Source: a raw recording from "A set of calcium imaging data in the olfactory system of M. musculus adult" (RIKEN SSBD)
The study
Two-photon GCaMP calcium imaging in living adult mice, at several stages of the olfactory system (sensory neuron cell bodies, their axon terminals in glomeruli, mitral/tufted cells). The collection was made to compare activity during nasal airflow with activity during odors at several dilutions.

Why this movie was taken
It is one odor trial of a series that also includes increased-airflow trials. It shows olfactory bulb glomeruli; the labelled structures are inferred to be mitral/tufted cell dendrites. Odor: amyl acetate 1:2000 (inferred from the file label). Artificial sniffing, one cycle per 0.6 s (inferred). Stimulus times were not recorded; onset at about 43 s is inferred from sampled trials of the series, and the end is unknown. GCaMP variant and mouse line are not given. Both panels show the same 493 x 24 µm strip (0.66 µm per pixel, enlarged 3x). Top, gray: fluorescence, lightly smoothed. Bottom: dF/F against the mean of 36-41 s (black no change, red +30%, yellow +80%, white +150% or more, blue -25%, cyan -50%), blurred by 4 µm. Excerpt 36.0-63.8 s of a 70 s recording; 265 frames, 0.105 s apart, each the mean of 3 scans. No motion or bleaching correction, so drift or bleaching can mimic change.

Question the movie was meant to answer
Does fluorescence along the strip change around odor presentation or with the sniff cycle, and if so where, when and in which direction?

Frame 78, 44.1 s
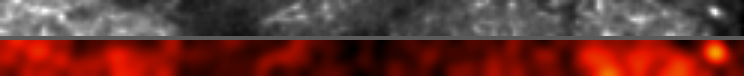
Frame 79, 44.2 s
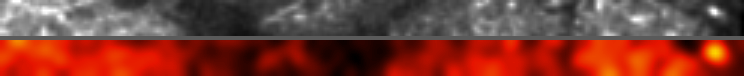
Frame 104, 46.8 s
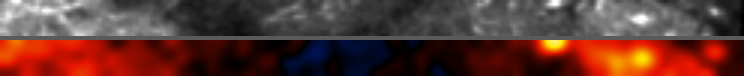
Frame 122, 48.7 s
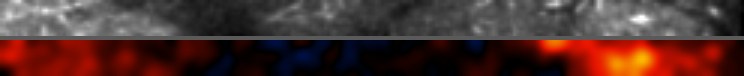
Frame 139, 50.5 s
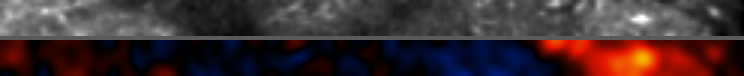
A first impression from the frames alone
Odor advances one glomerulus by about a quarter sniff cycle while its neighbours keep their timing. Notes: before odor, the right end peaks about 0.03 s before the left end and 0.1 s before the stretch right of the middle. During odor the leads grow to about 0.12-0.15 and 0.25 s, and the right end returns to near-alignment once its response is gone. At the first strong sniff (44.0-44.1 s) it already leads the left end by about one frame. The left end is also odor-excited but shows no comparable advance relative to the stretch right of the middle, so excitation alone may not be enough. Inference: a decline of about 5% per second under a 20% swing would move a peak by only a few milliseconds, so fading does not create the shift. Earlier threshold crossing by mitral cells is possible; a faster or nonlinear GCaMP signal during strong firing is the main alternative.

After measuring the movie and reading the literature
Odor shifts one glomerulus earlier in the sniff
In one odor trial, one patch of the mouse smell center peaked about a tenth of a second earlier in every sniff while it responded, and it did not do so in one trial with stronger airflow; this matches the odor timing code that the likely source study announces in its title.

What cannot be tested comes first: there is one odor trial, one glomerulus with the large shift, no airflow trace and no way to separate mitral from tufted dendrites or sensory terminals. Cause and site are therefore untested.

What is seen is clear. The dendrites in this strip follow the artificial sniff even without odor, each territory at its own phase. In non-overlapping windows the right-end glomerulus leads the left end by 5-44 ms before odor (6 of 6), 116-150 ms during it (9 of 9) and 10-58 ms afterwards (5 of 5). Against the stretch right of the middle the change is 131 ms, 0.22 of a cycle. The whole rise moves: trough, steepest rise and peak come 104-126 ms earlier, across the right-end territory and up to its border.

The processing of the movie is an unlikely source. A simulation with the 3-scan averaging and the real fading envelope, but no shift, recovers -1 ms. In-plane motion is tiny and equal in the control. Subtracting neighbouring signal leaves an advance of 91-110 ms. The excerpt contains the periods before and after. The strip is a single plane, so axial motion remains possible though unlikely.

In the airflow trial the same glomerulus brightens to a similar peak, yet its right-left lead is 9-28 ms in 9 of 9 windows. At overlapping brightness the lead is 116-144 ms with odor (7 of 7) and 12-28 ms with airflow (8 of 8), although mean brightness differs, 1.40 against 1.21. This disfavours indicator nonlinearity and excitation alone, the first reader's main concern; odor-specific calcium dynamics remain possible.

Several measurements go against a tidy story. The left end also advances, by 28 ms, without clean reversal. The lead is not established at the first strong sniff. The stretch left of the middle advances 91 ms under airflow, with a weak swing. An idea that both excited territories receive one shared odor-timed component was weakened by a column-wise test.

The result is real in this trial and very probably the point of the experiment. The likely source, Iwata et al. 2017, is titled 'Mechanosensory-based phase coding of odor identity in the olfactory bulb'; I could not open it. Of the papers I opened, the nearest is PMC7378796, where putative mitral cells advance firing during excitatory odors. Beyond that one, only the odor-versus-airflow contrast is left, and the likely source very probably has it.

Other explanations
1. Faster or nonlinear GCaMP at high calcium, about 0.1. Against: no advance with airflow at overlapping brightness; advance still 124 ms when odor brightness has fallen to 1.25; a static power law gives 0 ms; a one-pole indicator would have to go from slow to almost instantaneous with a large gain rise, but the swing went only from 0.076 to 0.085. Odor-specific calcium dynamics are not excluded.
2. Fading, below 0.01: simulation including the 3-scan averaging and the real envelope recovers -1±4 ms for none injected and 121±3 for 120.
3. Motion, about 0.03: in-plane sniff amplitude 0.02-0.06 raw px, as large with airflow. Axial motion untested.
4. Sniff-clock drift, below 0.01: reference at 514-535 ms to 56 s.
5. Neuropil bleed, about 0.03: subtracting 0.3 or 0.5 of the neighbour, or 0.5 of the dark area, still leaves an advance of 91-110 ms.
6. Late-cycle inhibition as the circuit cause: not excluded; a variant of the best explanation.

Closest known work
Nearest opened: PMC7378796 (passages). In anesthetized mice putative mitral cells advance firing during excitatory odors (268.6 to 206.7 ms after inhalation), graded with rate; putative tufted cells do not (150 vs 160 ms). Same: odor-evoked advance. Differs: spikes of single cells, about 60 ms, graded with excitation; here a whole glomerulus, about 105-130 ms, and airflow excitation of similar peak gives none. Left as new relative to it: only that odor-versus-airflow contrast in one glomerulus, which is very probably Iwata et al. 2017.
Iwata et al. 2017: no PMC copy found, not opened; same claim by title and recollection, probably the same recording.
PMC8059884 (passages): glomerulus- and odor-specific input latencies; glutamate imaging, single inhalations.
PMC6597857 (opened for 'Iwata' only, no match; abstract): inhalation-linked GCaMP dynamics across cell types; no odor-versus-airflow phase comparison in the abstract.

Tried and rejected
Rejected: decay-only change; fading and 3-scan averaging, with injected-shift control; in-plane motion, with a 3 px control recovered as 2.85-3; static nonlinearity; overlapping-window inflation (non-overlapping windows agree); neuropil subtraction; a single bright dendrite.
Weakened: shared-component reading.
Went against a simple 'odor moves phase, airflow never does': the stretch left of middle advances 91 ms [54, 122] in the airflow trial. Its swing is only 3-5%, it may mix sources, and it is near the neighbour's border, but it is not explained.
Inconclusive: lead at the first strong sniff.

